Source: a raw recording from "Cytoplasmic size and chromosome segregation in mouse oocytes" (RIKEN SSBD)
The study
The authors halve or double the cytoplasm of mouse oocytes, film them and controls alongside, and ask whether cytoplasmic size affects the acentrosomal spindle and the segregation of chromosomes in meiosis I.

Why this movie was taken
It is one of many recordings made to compare oocytes of different cytoplasmic size. Whether this oocyte was halved, doubled or a control was not recorded, nor was its stage at the first frame. Confocal. Left panel: fluorescence, a maximum projection of 11 planes 4 µm apart; green (EGFP) is probably spindle microtubules and magenta (mCherry) probably chromosomes, both inferred because the archive names no markers. Right panel: transmitted light, middle plane only. Field 53 µm, 0.119 µm per pixel; 200 frames about 4.87 min apart, 0 to 968.7 min; 21 frames are missing and black. Jumps of the whole field are probably the microscope re-centring. The field need not hold a whole oocyte, and the record does not say whether more than one was filmed. Images are smoothed, contrast is fixed per channel, bleaching is uncorrected, and a weak channel may show mostly background. Not chosen for its content; it may be uneventful.

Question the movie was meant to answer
How do the spindle and chromosomes of this oocyte behave over time in meiosis I, and does the oocyte divide during the recording?

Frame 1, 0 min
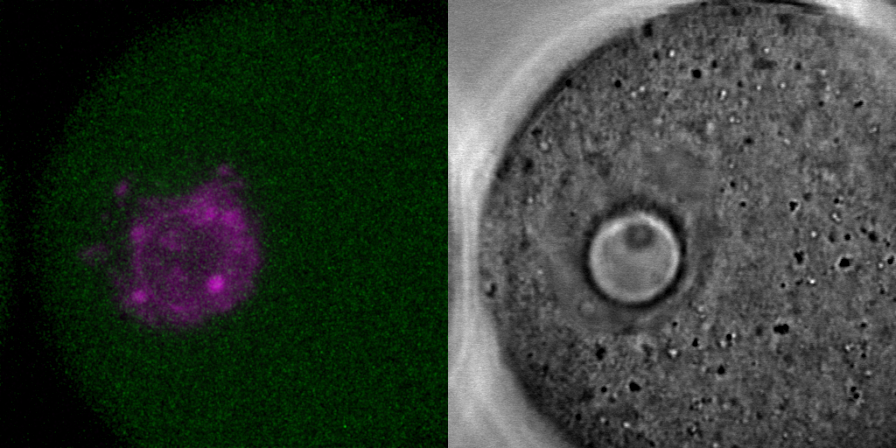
This is a mouse oocyte, apparently still in prophase I arrest or just leaving it. A fully grown oocyte keeps its paired homologous chromosomes in a large nucleus, the germinal vesicle, until Cdk1 activation breaks down the envelope. With no centrosomes, it then builds its spindle from many microtubule-organising centres and chromosome-driven nucleation, aligns the bivalents, and moves the spindle to the cortex so that anaphase I sheds half the homologues into a small polar body. The experiment asks whether cytoplasmic volume, which sets the supply of spindle components and dilutes nuclear and checkpoint signals, changes spindle form and segregation accuracy.

Here the nucleolus is intact, a sphere about 11 µm across with one vacuole-like inclusion, sitting in a smooth, granule-free zone that is probably the nucleus and lies closer to the visible cortex than to the cell's interior. The presumed chromatin marker wraps the nucleolus as a diffuse shell, with brighter foci that are probably clustered pericentromeric heterochromatin and a few patches farther out; individual bivalents are not resolved. The presumed microtubule marker is spread evenly through the cytoplasm, so no spindle has formed. The nuclear boundary is indistinct, so breakdown may be near, but the persisting nucleolus argues it is not complete.

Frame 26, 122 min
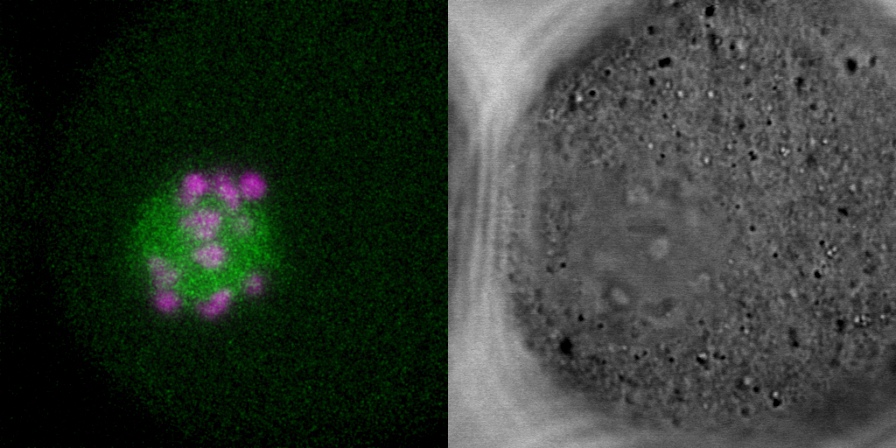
The oocyte has entered meiosis I and built a spindle. The nucleus was still outlined at 10 min. At 15 min the nucleolus had shrunk from about 11 to 8 µm under a tightening rim of chromatin, and by 19 min it had vanished and the chromatin had condensed into a tight cluster, so nuclear envelope breakdown probably fell between 10 and 19 min, as expected from rising Cdk1 activity. The microtubule marker was still diffuse then. A first local rise beside the chromosomes appeared at 34 min and a distinct mass had formed by 44 min, probably reflecting chromatin-driven (Ran-GTP) nucleation joined by microtubule-organising centres. The spindle region also excludes cytoplasmic granules.

The microtubule mass lengthened to about 25 µm by 83 min, then shortened steadily, and is now a rounded body about 17 µm across, with separate chromosome clumps around its rim and a few over its middle. An elongated spindle turning toward end-on view would look like this, its prometaphase chromosome belt appearing as a ring. A real rounding is the alternative: early spindles in mouse oocytes form an apolar sphere before they elongate [PMC12457643]. The projection cannot separate them. No metaphase plate, anaphase or polar body is visible, and the spindle remains off-centre, near the same side of the cortex.

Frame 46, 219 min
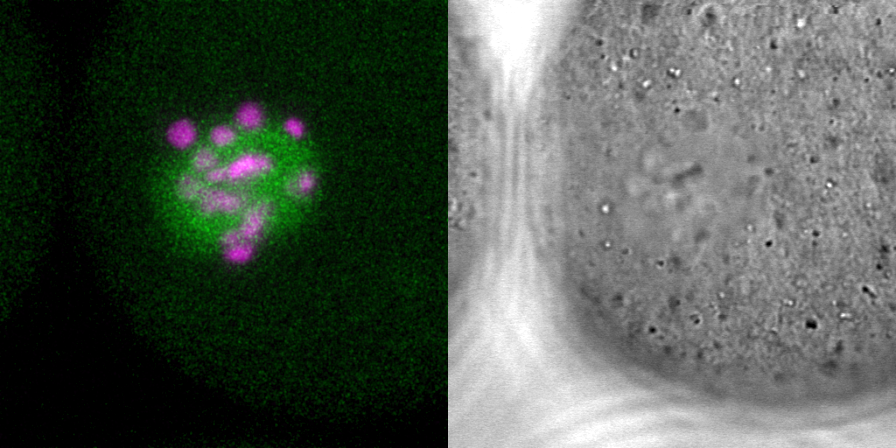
The oocyte stays in prometaphase I, with chromosomes moving on a compact spindle but not reaching a metaphase plate. The presumed microtubule marker remains a rounded mass about 17–20 µm across with no clear poles. At 156 and 170 min the chromosomes formed a loose oblique band with microtubules on both sides. By 185 min they were spread around the rim and over the middle again, and they remain scattered. Bivalents are probably still being captured and released, or the spindle is turning. The bar about 6 µm long near its middle may be one stretched bivalent or two touching.

Because the mass stayed round when the band was visible, the earlier end-on explanation now looks weaker; a genuinely short, ball-like spindle is at least as likely. In other mouse oocytes, chromosomes commonly spread over such a microtubule ball before stable bipolarity and alignment.

The spindle remains off-centre, without clear cortical migration, anaphase or polar body formation.

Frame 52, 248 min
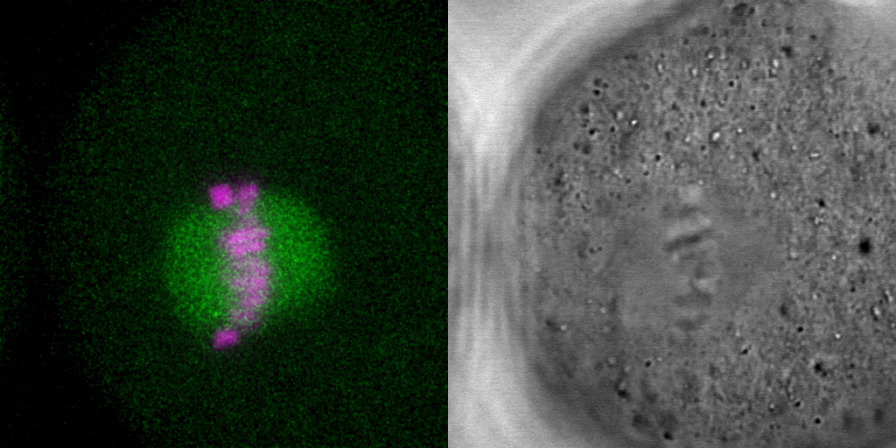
The bivalents have gathered into a belt across the spindle, so a bipolar axis is now evident. From 219 to 229 min, chromosomes at the flanks drew inward. The broad, scattered array then narrowed progressively, and by 248 min it is a slightly curved band about 19 µm long and mostly 5 µm wide, with microtubules on both sides. In transmitted light, short rods lie mostly across the band, as expected if bivalents are pulled toward opposite poles, though biorientation is not directly shown.

Many chromosomes kept their relative order while the array narrowed, which suggests that a tilted belt turned edge-on, probably with some true congression; the projection cannot separate these. This revives the oblique-view explanation for the earlier scatter and weakens repeated capture and release.

The microtubule mass is still about 20 by 17 µm, without focused poles, so the spindle really is short and broad. Chromosomes at both ends of the belt sit at or beyond its edge, so a tight metaphase plate is not established. The spindle remains off-centre, without anaphase or a polar body.

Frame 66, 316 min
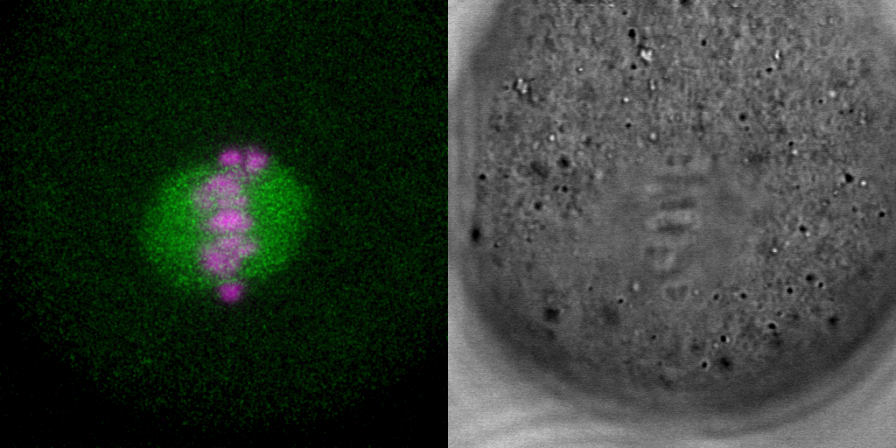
The oocyte is in late prometaphase I, and a single bivalent has strayed as far as a spindle pole and returned while most hold their alignment. At 258 min one chromosome lay about 5 µm off one end of the belt, at the spindle's edge. Probably the same one was about 7 µm off at 263 min and about 10 µm off at 277 min, at the outer margin of one pole, while a second sat about 7 µm off on the opposite half-spindle. The second had rejoined the others by 287 min. The first came back through about 7 µm at 292 min and 6 µm at 297 min, reached the belt's flank at 302–307 min and had merged by 316 min.

Because the rest stayed in a band, spindle tilt alone cannot explain this, so it was probably real congression. Kinetochore attachment correction, perhaps by Aurora kinases, with motor-driven transport could produce it. The last note therefore discounted capture and release too strongly.

In transmitted light, a ladder of short rods lies along the spindle axis, as expected for bivalents under bipolar tension. The spindle is still about 20 by 15 µm and blunt-poled, and chromosomes protrude at both belt ends. Its centre lies about 6 µm from the oocyte's centre in projection, slightly deeper than at 248 min, so there is no cortical migration yet, and no anaphase.

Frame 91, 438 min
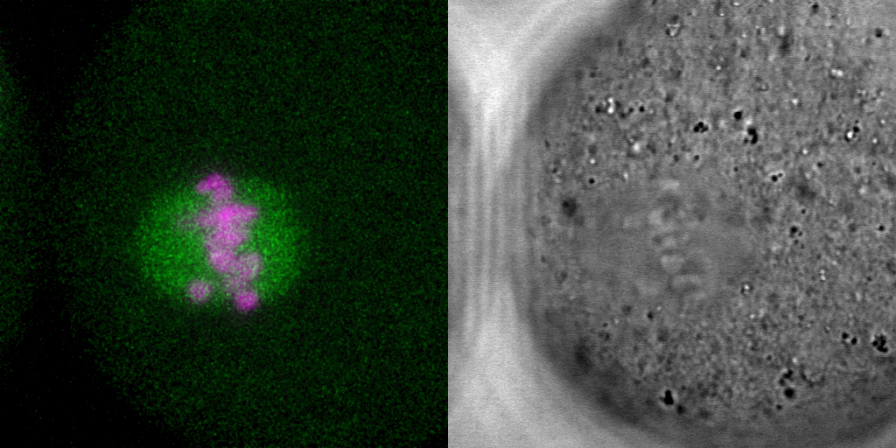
The oocyte remains in late prometaphase I, with a bipolar belt that individual bivalents still leave while the whole spindle turns. At 336 min a chromosome sat about 8 µm off an otherwise tight belt, deep in one half-spindle. By 355 min the belt had opened into a broad array of separate clumps, and by 380 min it was edge-on again. Such a reversible change is best explained by tilt of the plate, which strengthens that reading of the scatter at 185–219 min. A single displaced chromosome, again visible about 5 µm from the belt at 438 min, is harder to explain by tilt, so attachment correction probably continues and may help keep the checkpoint active.

The spindle axis swung one way and then back, while the spindle stayed about 20 by 15 µm and blunt-poled. Since 419 min one pole has gone from about 13 to 6 µm from the side cortex. This may be the start of actin-driven migration, but pole reorientation or rolling of the oocyte could produce it. No anaphase or polar body has appeared.

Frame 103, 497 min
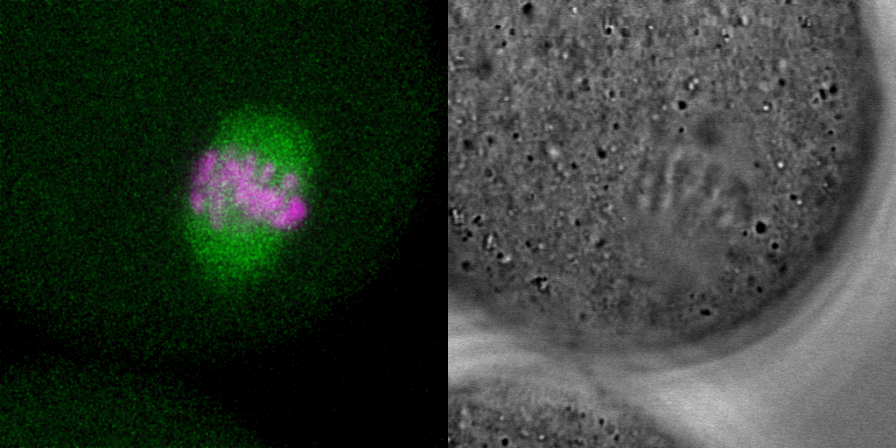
The oocyte remains in meiosis I before anaphase, with most bivalents held in a belt on a more clearly bipolar spindle that now sits nearer the cortex. The belt opened into separate clumps by 467 min and regathered by 497 min into a broad band about 14 by 7 µm, probably the plate tilting again. The bivalent displaced at 438 min is no longer distinct, so it may have congressed or be hidden in projection. In transmitted light, rods lie along the spindle axis, consistent with bivalents under tension. The microtubule mass now measures about 22 by 14 µm with narrower ends, suggesting modest elongation, though viewing angle contributes.

The cortical approach has progressed. In projection the chromosomes lay about 6–10 µm from the oocyte's centre at 419–433 min, 14–17 µm away at 448–477 min and about 13 µm away now, with one pole about 6 µm from the cortex. In other mouse oocytes an actin-driven move to the cortex precedes anaphase I [PMC6168559], so this is probably that migration. The spindle also swung through most of a right angle and shifted past the contact with a neighbouring oocyte, so rolling of the oocyte contributes and could account for part of the apparent move. No polar body is visible.

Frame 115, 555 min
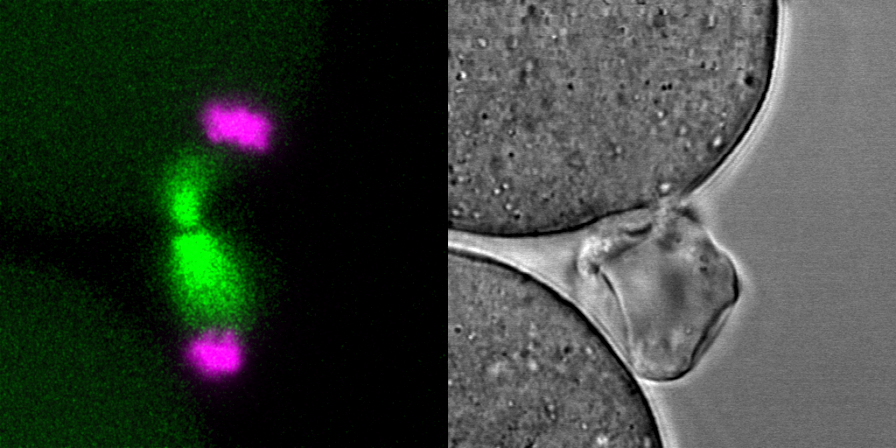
The oocyte has completed anaphase I and is extruding its first polar body. The bivalents still formed a belt at 516 min; by 521 min two parallel chromosome sets stood about 9–10 µm apart inside a still undivided spindle, so APC/C had probably triggered cyclin B and securin loss, letting separase free the homologues. The sets were about 18 µm apart at 531 min, 25 µm at 545 min and 27 µm by 555 min, probably through spindle elongation and then movement of the new polar body.

By 531 min the microtubules had gathered into one bright central bundle and the cortex had already protruded around the outer set, with a smaller bleb beside it. By 545 min a furrow, presumably actomyosin-driven, pinched the central spindle into two bright bundles with a dark gap at the neck, consistent with a midbody. The polar body is a crumpled, granule-poor cell about 20 µm across. A clear bulge on the oocyte side has rounded up by 555 min.

One set stays in the oocyte. No chromosome lay between the sets at 521 min; a small tail trails the retained set at 545 min but is gone by 555 min, so no persistent laggard is visible, although equal segregation cannot be counted here. The spindle's cortical position before anaphase, about 12–15 µm off-centre in projection, set up the asymmetric division; a further push into the cortex after anaphase onset, known in other mouse oocytes [PMC6168559], may have helped.

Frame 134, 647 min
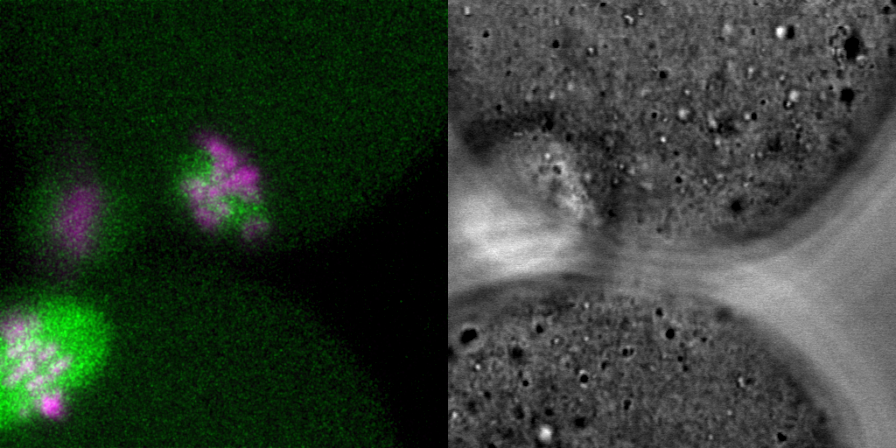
The oocyte has finished telophase I and appears to be entering meiosis II without an intervening interphase. The central spindle stayed narrow-waisted while dimming, probably as falling Cdk1 activity changed microtubule dynamics. It had thinned to a thread by 613 min, was barely traceable at 618–623 min and could no longer be followed by 628 min; loss of the bridge is consistent with abscission, which is not directly shown. The dark gap taken for a midbody at 555 min was not clear at 570–604 min, so that reading is less certain.

The retained chromosomes loosened from a compact mass into separate, still condensed clumps by 633 min. Microtubules had gathered on one side of them by 628–633 min and were interspersed among them by 638–643 min, close to the cortex, so a meiosis II spindle is probably assembling as Cdk1 activity rises again.

The polar body's chromatin has become faint and smooth, and its microtubules have nearly gone, suggesting decondensation or decline, though depth may contribute. The brighter spindle in view since 638 min belongs to the neighbouring oocyte, whose stage is unclear.

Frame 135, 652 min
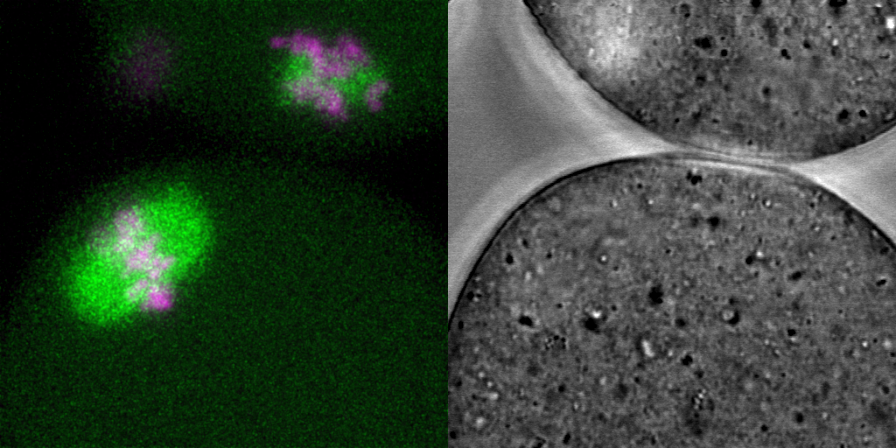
The divided oocyte is still organising its meiosis II chromosomes, with little real progress in 5 min. Its separate, condensed clumps now spread over about 14 µm, with microtubules in patches among them, but neither poles nor a plate can be distinguished. Their changed orientation and the roughly 5 µm shift of the polar body's chromatin relative to them suggest that the oocyte rolled slightly or was refocused, so the polar body's further dimming need not mean chromatin decline.

The two oocytes' chromosome groups kept their spacing, so the field has been re-centred, bringing the neighbour's whole spindle into view. It is bipolar, about 20 by 12 µm, with broad half-spindles on either side of an irregular chromosome belt. A bright chromosome clump protrudes at one end of the belt, so alignment looks incomplete. The spindle is almost as long as the first oocyte's before anaphase I but narrower, and it lies roughly parallel to the nearby cortex, whereas the first oocyte's had one pole toward the cortex. Length favours meiosis I and orientation suits a metaphase II spindle. No polar body is visible beside it, but only part of this oocyte is in view, so its stage cannot be settled.

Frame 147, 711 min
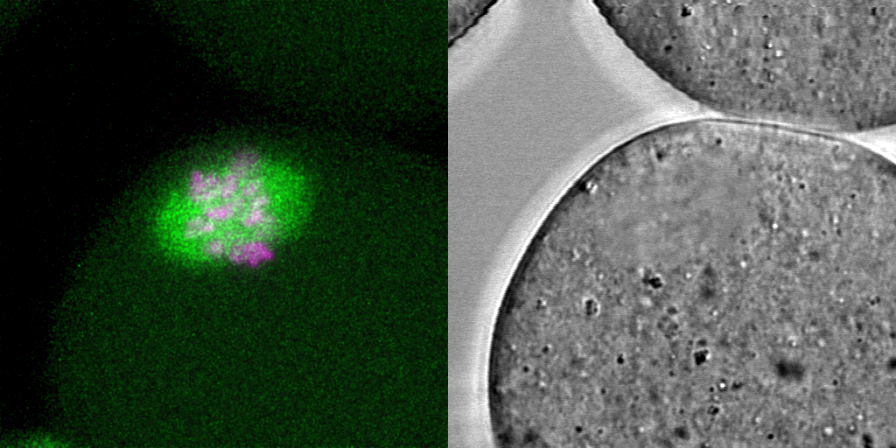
The neighbouring oocyte, now followed alone, still holds a bipolar spindle before anaphase, but its chromosomes no longer form a narrow belt. The belt persisted until 691 min, with a small clump repeatedly visible on one half-spindle. It opened by 701 min, and by 711 min separate clumps cover about 10 by 14 µm. The spindle, still about 19 by 12 µm, turned slightly and dimmed without dividing into two half-spindles. Plate tilt is the likeliest explanation, as in the first oocyte. True loss of alignment or very early anaphase seen obliquely is possible, but no two chromosome sets have separated.

The bright clump stays at the belt's end throughout, at or outside the microtubule edge, so it travels with the spindle and is probably a group of peripheral chromosomes rather than one being transported. The spindle remains a few micrometres from the cortex without a bulge.

The divided oocyte's chromosomes were still scattered around sparse microtubules at 672 min, and left view after 677 min with no meiosis II plate yet seen. The cell itself stays in view, pressed against the neighbour.

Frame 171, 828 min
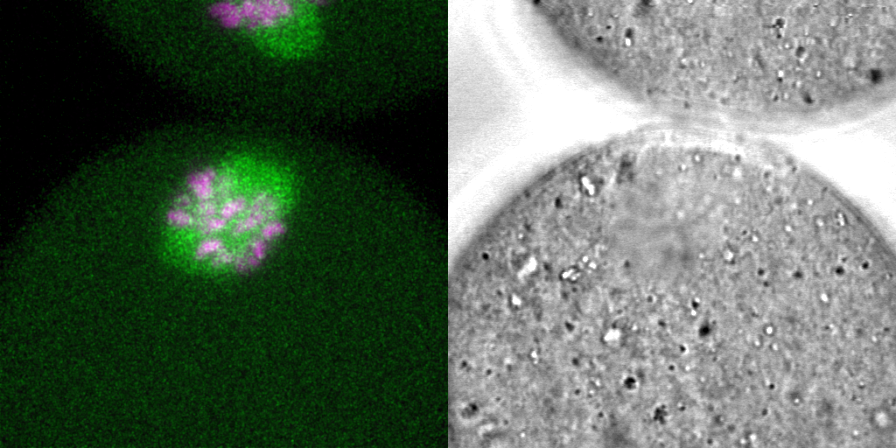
The neighbouring oocyte is still before anaphase, and its spindle alternates between edge-on and oblique views rather than losing its plate. The chromosomes regathered into an irregular belt with microtubules on both sides at 730–760 min, which argues against the early anaphase allowed at 711 min. They opened at 769 min, narrowed again at about 779 min, and then spread into separate clumps over about 14 µm that remain at 828 min, with no two sets parting.

The microtubule mass looked about 21 µm long while the belt was narrow and about 18 µm, rounder, once it opened. That shortening is what tilt predicts, although some true misalignment could be hidden by the projection. The bright end clump resolves into separate chromosomes by 789 min, supporting its reading as peripheral chromosomes.

The spindle stays just beneath the cortex, without a bulge. The divided oocyte stayed pressed against the neighbour throughout, so the condensed chromosomes and half-spindle that re-enter inside it at 828 min are its own. It has therefore built a meiosis II spindle close to its cortex since 677 min; rolling and re-centring bring it back into view. Part of a further oocyte's spindle also showed at the field's edge at about 720–755 min.

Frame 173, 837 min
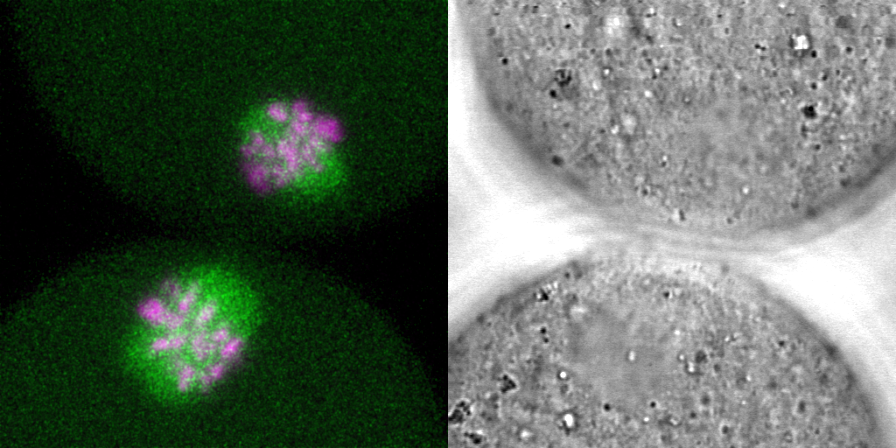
Both oocytes are still holding condensed chromosomes on intact spindles, with no anaphase in this 9 min step. In the neighbouring oocyte, several chromosomes appear as short rods pointing toward the microtubule-rich ends. This is expected of chromosomes pulled toward opposite poles, though attachment is not shown directly. The chromosomes still span about 14 µm, so the plate probably remains tilted, and a bright clump sits at one edge again, perhaps peripheral chromosomes overlapping. The spindle stays a few micrometres beneath the cortex without a bulge.

The upper oocyte, the one that divided, now shows its whole meiosis II spindle, roughly 14 by 10 µm, close to its own cortex. Its chromosomes crowd about 12 µm of it, densest at two opposite edges, with microtubules stronger on one side than the other. Continuous chromatin between these edges argues for an obliquely seen plate rather than separating sets.

The field was re-centred, but the spindles also shifted sideways relative to each other by several micrometres, so the oocytes are probably rolling or sliding.

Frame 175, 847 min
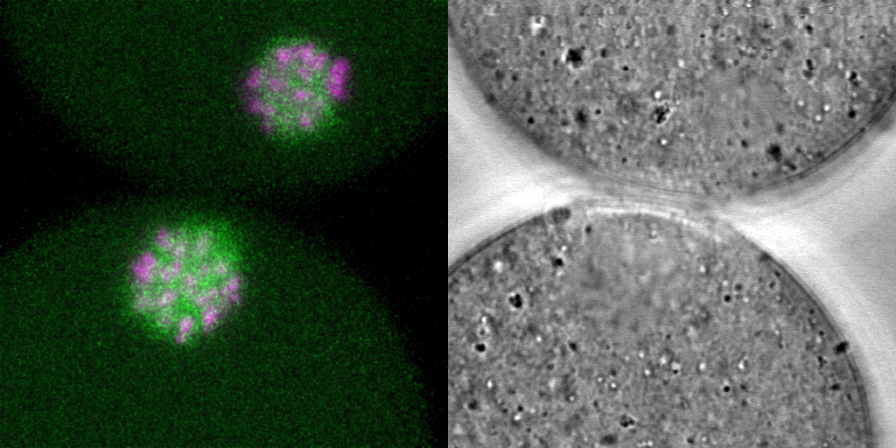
Both oocytes hold their chromosomes on undivided spindles, which have turned toward end-on view over these 10 min. In the upper, divided oocyte, the microtubule-rich cap on one side of the chromosomes thinned by 842 min and is gone by 847 min. Separate clumps now lie around the rim of a round body about 13 µm across, with a few over its middle. That is what a metaphase II plate seen nearly down the spindle axis would show, and it strengthens the earlier choice of an oblique plate over separating sets.

The neighbouring oocyte's spindle shortened in projection from about 18 to 16 µm. Its rods became shorter and more dot-like, as expected for chromosomes viewed closer to their long axis, and its bright clump kept its place at the rim.

The granules changed in both oocytes while the spindles stayed about 26 µm apart, so rolling, with some refocusing, is likelier than simultaneous spindle collapse. Neither cortex bulges, so the upper oocyte shows no sign of leaving meiosis II.

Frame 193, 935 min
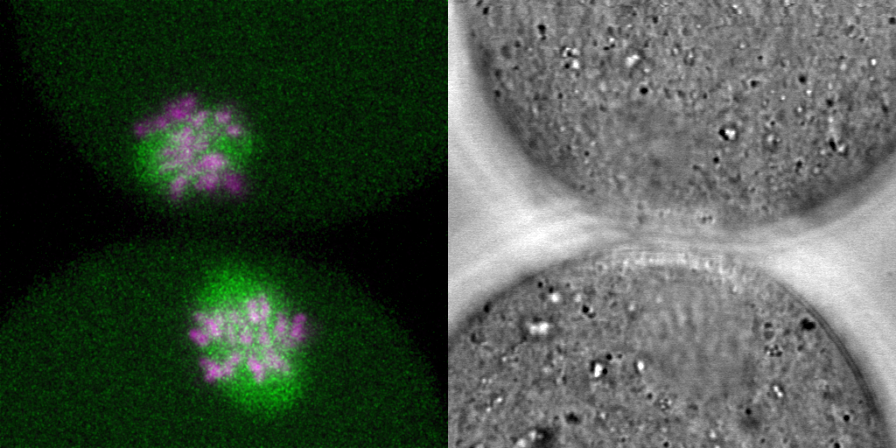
Both oocytes are holding bipolar spindles without anaphase, and this interval supports plate tilt over collapse or alignment loss. In the upper, divided oocyte the clumps formed a belt about 13 by 8 µm between two half-spindles from about 857 to 886 min, confirming that its earlier round form was an oblique plate. Seen from the side, its meiosis II spindle is about 17 by 10 µm, smaller than its own meiosis I spindle of about 22 by 14 µm. The belt reopened by 891 min and was edge-on again at 925 min. At 935 min chromosome groups project beyond the microtubules at both ends of the belt, crosswise to the spindle, so they are not separating sets. More than 300 min after it divided, this oocyte is probably in metaphase II arrest.

The neighbour's spindle looked rounder, about 16 by 13 µm, at 920 min, but is about 19 µm long again at 935 min, with chromosomes between two microtubule-rich ends. Its rods again lie along the spindle axis, as expected for chromosomes under tension.

The spindles shifted back and forth relative to each other, so the oocytes are probably rolling. The neighbour has now shown no anaphase for over 280 min. A checkpoint-delayed meiosis I or metaphase II arrest could explain this.

